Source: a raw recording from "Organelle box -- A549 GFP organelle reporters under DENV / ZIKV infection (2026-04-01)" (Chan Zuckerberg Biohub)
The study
Live A549 human lung adenocarcinoma cells, each well carrying one GFP-tagged organelle marker (SEC61B, TOMM20, EEA1 or CLTA), were imaged in 3D every 6 h by spinning-disk confocal. Wells were uninfected, Dengue-infected or Zika-infected, with two replicate wells per condition.

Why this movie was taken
It is one field of many in a systematic collection, not chosen for what it shows. It comes from Dengue well D3; this marker has 18 Dengue fields (D3, D4), 17 Zika (D5, D6) and 17 uninfected (D1, D2). Left panel: GFP-tagged CLTA, a marker for clathrin-coated vesicles, as a maximum projection that may not span the whole cell depth; gamma 0.7, fixed contrast, brightest parts can saturate. Right panel: label-free phase of the same field, one plane, reconstructed from brightfield. Scale 0.352 µm per pixel. Only 4 frames, at 0, 6, 12 and 18 h after the first; filming began a few hours after virus was added, exact delay and dose not given. No channel reports which cells are infected. Cells can move, divide or detach unseen between frames. Bleaching, drift and focus are uncorrected. Fields of one well may overlap and are not independent replicates.

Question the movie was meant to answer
In a well given Dengue virus, do the CLTA-GFP distribution and brightness, or the cells' shape, number and position, change over 18 h, and does any change differ from that in uninfected or Zika wells?

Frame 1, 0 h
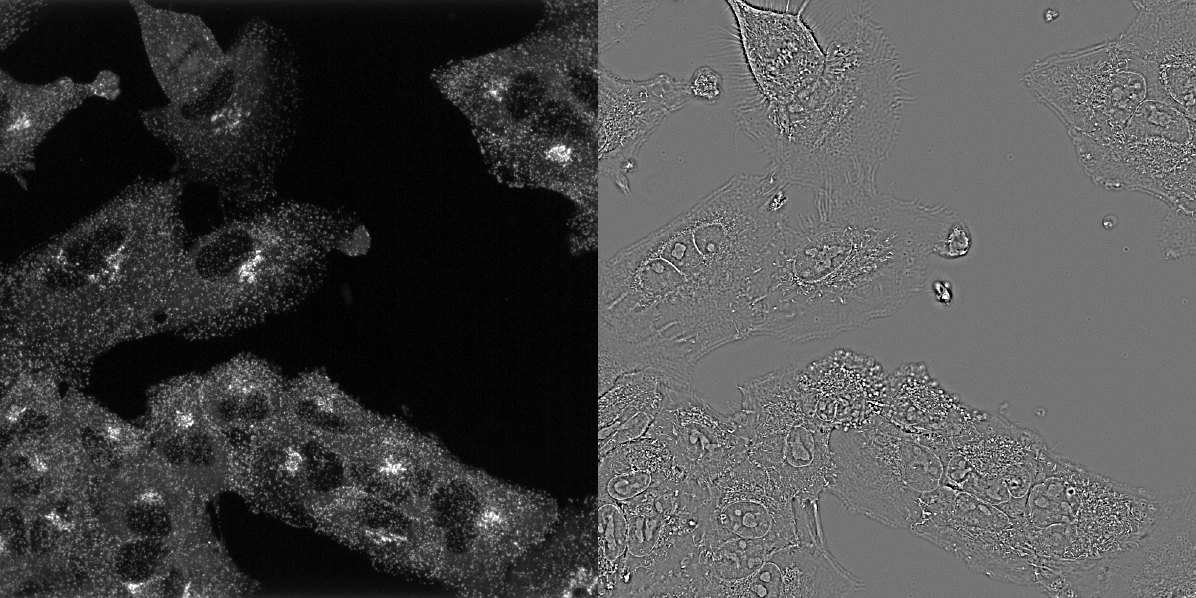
These A549 cells run a working clathrin system and at least one is dividing; nothing in it yet marks any cell as infected. Clathrin light chain A joins heavy chains to form coats that cycle between a free cytosolic pool and membranes: at the surface coats pinch off endocytic vesicles, and at the trans-Golgi network and endosomes they sort cargo such as lysosomal enzymes. CLTA-GFP shows all three pools: fine puncta scattered to the cell margins, probably mostly surface pits and vesicles; a dense cluster beside most nuclei, where the Golgi and recycling endosomes normally sit; and a diffuse haze that leaves the nuclei dark.

In other work, dengue virus commonly enters by clathrin-mediated endocytosis, replicates on ER membranes and leaves through the Golgi. Because virus was added hours ago, much of the first entry has probably already happened, so the movie mainly tests whether later infection disturbs clathrin sorting or cell survival.

Most cells are flat, adherent and grouped in islands, with intact nuclei and nucleoli. One compact cell trailing retraction fibres is in metaphase: its nucleus and juxtanuclear cluster are gone, and a straight dark bar of aligned chromosomes, about 13 µm long, excludes CLTA-GFP to about half the level beside it. The brighter haze flanking the bar is probably clathrin on the spindle, where CLTA-GFP sits in other mitotic human cells (PMC2994903). Two other cells carry rounded protrusions, one nearly free of puncta, which also occur without infection.

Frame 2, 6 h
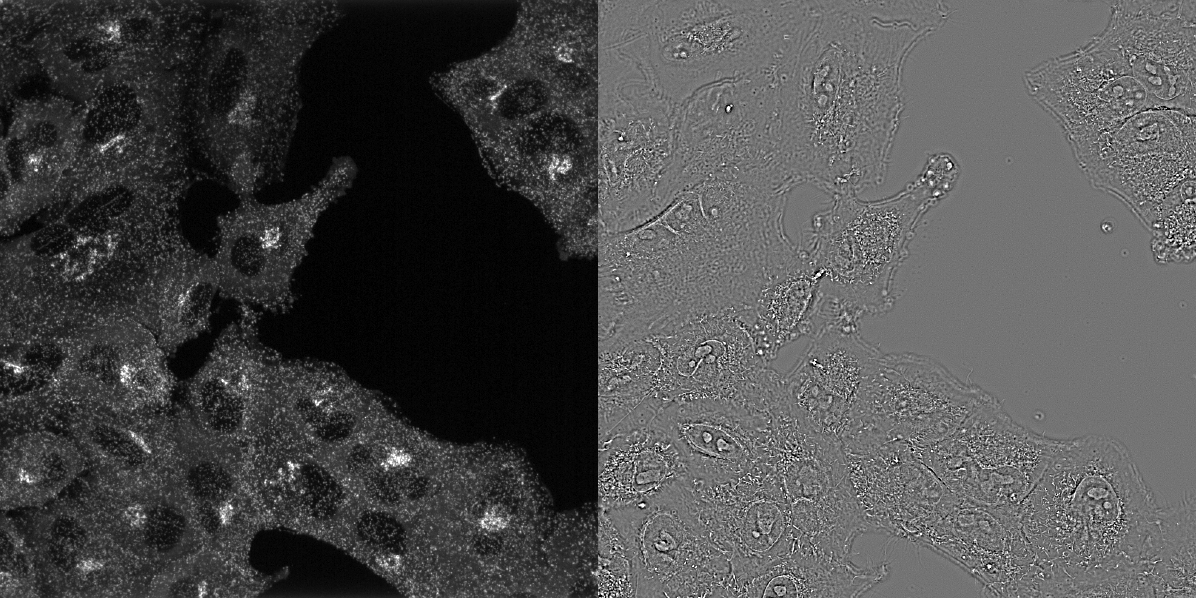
These A549 cells are spreading, moving and probably dividing, with no visible loss of cells or clathrin organisation. The separate islands on the left have grown together, closing most of the gap between them, and the granular cells edging the lower island now lie flatter. Where one large cell bordered the cell with two nuclei or a deeply lobed one, two smaller cells now sit, joined at a narrow contact, each with its own juxtanuclear CLTA cluster; the clearer nucleus has roughly half the earlier area. They may be its daughters, though that mitosis was not caught and one could have migrated in.

CLTA-GFP still marks puncta out to the margins and a cluster beside most nuclei, so coats apparently still form at both sites. What is probably the same binucleate or lobed-nucleus cell keeps extended, broken-up perinuclear clusters, a layout it already had at 0 h. Puncta look slightly dimmer in places, which thinner cells or bleaching could explain.

The metaphase cell is gone from beside its flat neighbour, and no rounded mitotic cell remains there. Flat cells with nuclei, puncta and compact clusters now fill that side, and two of them may be its daughters, but six hours of movement leave the lineage unproved. Early infection could still be silent here.

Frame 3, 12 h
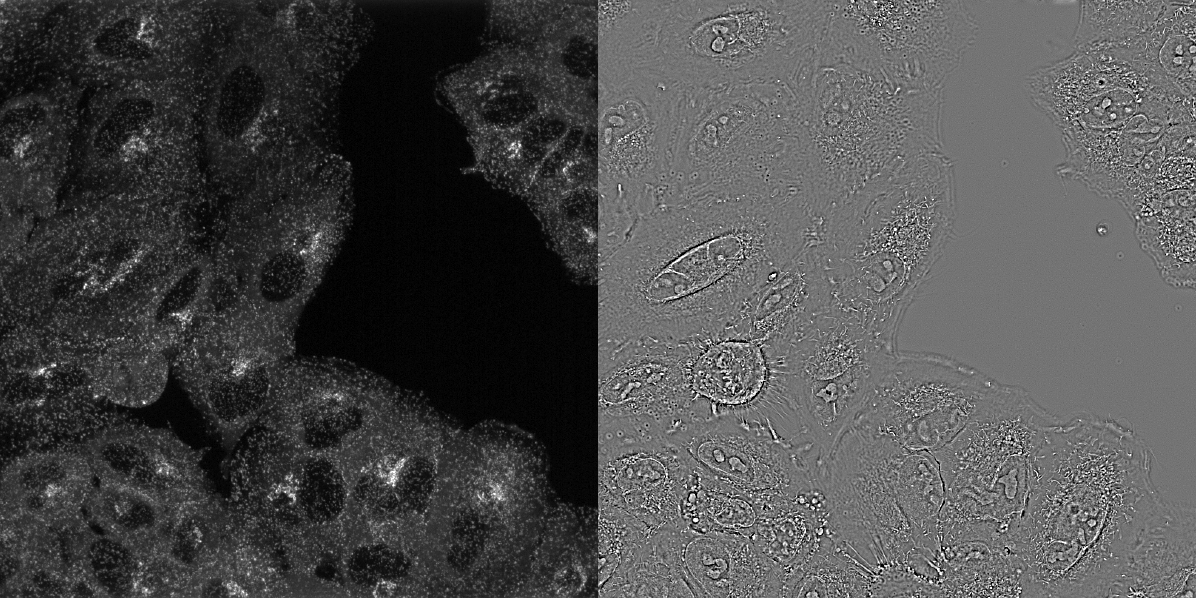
A cell in the left-hand island has entered mitosis, while its neighbours keep spreading. It has rounded up on a fringe of retraction fibres, which hold a rounding cell to the substrate, and has lost its nuclear shadow and juxtanuclear cluster. A faint dark bar crosses its centre with brighter CLTA-GFP haze on both sides, the arrangement of the metaphase cell at 0 h, so the bar is most likely a chromosome plate between the two halves of a clathrin-bearing spindle. Small puncta persist, as expected if coated pits stall at the surface: in other cells clathrin endocytosis shuts down in early mitosis while pits remain (PMC3924242). Bare substrate lies beneath the rounded cell, partly crossed by its fibres.

The cell that carried a bulbous tail at 6 h has probably respread into a broad, smooth-edged cell, helping close the gap beside it. The clusters of the binucleate or lobed-nucleus cell now lie in a more linear band between and along its nuclear lobes.

In the lower island a cell at the bottom edge of the field has pulled in on thick retraction fibres, and CLTA-GFP there is smooth, with about a third of the puncta density nearby. It could be rounding for mitosis or retracting in early injury; its body is cut off. A nearby cell is fringed with small blebs but keeps its cluster. Elsewhere puncta and clusters persist, so no field-wide clathrin disruption suggests dengue damage.

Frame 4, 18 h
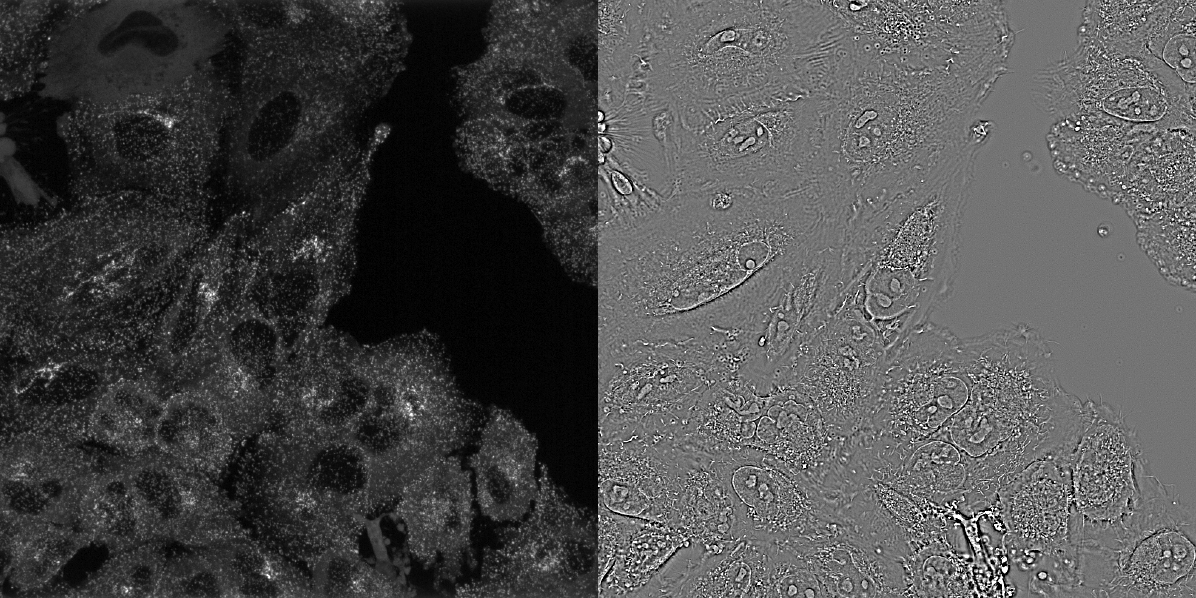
Several cells now look damaged, while the mitosis seems to have finished: near where the rounded cell stood, two cells lie side by side with re-formed nuclei and CLTA puncta, most likely its daughters, and the gap beneath has closed.

At the left edge and within the lower island, two cells have collapsed into thin, branched or beaded remnants, leaving gaps. Their CLTA-GFP is smooth, without puncta, which fits retraction and death. A third cell, at the top, has lost all detectable puncta and its juxtanuclear cluster, yet stays flat with nucleus and nucleoli visible, so mitotic rounding cannot explain it. The cell there at 12 h had normal puncta and a similar mean cytoplasmic signal, so clathrin has probably left membranes for the cytosol rather than been lost. The nucleus holds only about 30% of the cytoplasmic signal, which argues against free GFP, small enough to enter it. Energy loss alone fits poorly, because stripping coats uses ATP (PMC4436892); failed recruitment to membranes in an early dying cell is a guess.

Beside the lower remnant, two compact cells stand apart across open clefts but keep puncta, with only loose clusters. They may be new daughters of the large cell there at 12 h, or retracting.

Elsewhere puncta persist as sharply as before but dimmer, and many juxtanuclear clusters look looser and weaker. Late dengue injury could cause these losses, but so could crowding, imaging stress or ordinary turnover.

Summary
A549 cells recycle clathrin between cytosol and membranes, building coats that take up cargo at the surface and sort it at the trans-Golgi network and endosomes. CLTA-GFP showed this layout at 0 h: scattered puncta, juxtanuclear clusters and a cytosolic haze. One cell was then in metaphase, its chromosomes a dark bar between brighter haze, probably spindle clathrin. By 6 h that cell was gone, the islands on the left had merged, and two smaller cells suggested another division. At 12 h a second cell rounded up with a similar, fainter plate, while a cell at the lower edge had pulled in; by 18 h two adjoining cells with nuclei and puncta lay near the rounded cell's place, supporting mitosis followed by reassembly of coats. Most cells kept puncta throughout, so coat formation probably continued. Local damage was clear at 18 h: two cells had collapsed into puncta-free remnants, and a flat third cell had lost its puncta and cluster. Spreading and division thus continued until isolated losses appeared late, without general collapse of the sheet.

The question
Within this field, yes: cells spread from about 54% to 78% of the area, and CLTA became diffuse in two mitotic cells and, without mitosis, in three cells at 18 h. Mean CLTA-GFP in cells fell about 26% and the density of bright puncta about 36%. Two uninfected fields also spread, yet lost only about 1 and 7% of mean signal and 16 and 17% of bright puncta; one Zika field lost 8 and 15%. Bleaching and spreading alone therefore explain this fall poorly, and puncta stayed equally sharp, so gross focus loss does too. But two other dengue fields varied, losing 16 and 24% in the same well and 7 and 14% in the other, the latter close to uninfected. Collapsed cells also appeared in both those dengue fields but not clearly in the uninfected ones. Six fields, overlap within wells and no infection marker cannot assign any of this to dengue. Cell number cannot be judged reliably because cells cross the field edges.

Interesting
1. The flat cell at the top at 18 h has diffuse CLTA, no puncta and a dark nucleus. Its cytoplasmic signal matches that of the cell there at 12 h, so coats probably disassembled; nuclear exclusion argues against free GFP. The loss of puncta is clear; its cause is not. Image every few minutes with transferrin uptake, an adaptor marker (AP2), a death dye and dengue NS3 or envelope staining.

2. Juxtanuclear clusters look looser and weaker at 18 h. The brightest CLTA signal fell about 47% here, against 20 and 27% in the uninfected fields and 30 to 34% in the other dengue fields. The trans-Golgi network or endosomes may be dispersing, through infection or stress. Confidence is low, because cell thickness and focus at the cluster's depth could contribute. Measure cluster compactness in full stacks, with Golgi and viral staining, across all conditions.

3. The binucleate or lobed-nucleus cell keeps extended CLTA clusters, lying in a band between and along its nuclear lobes by 12 h. Its Golgi may stay distributed around the lobes or several centrosomes. Confidence is moderate for the layout, low for the cause. Label DNA, centrosomes, microtubules and Golgi in such cells and in ordinary ones.

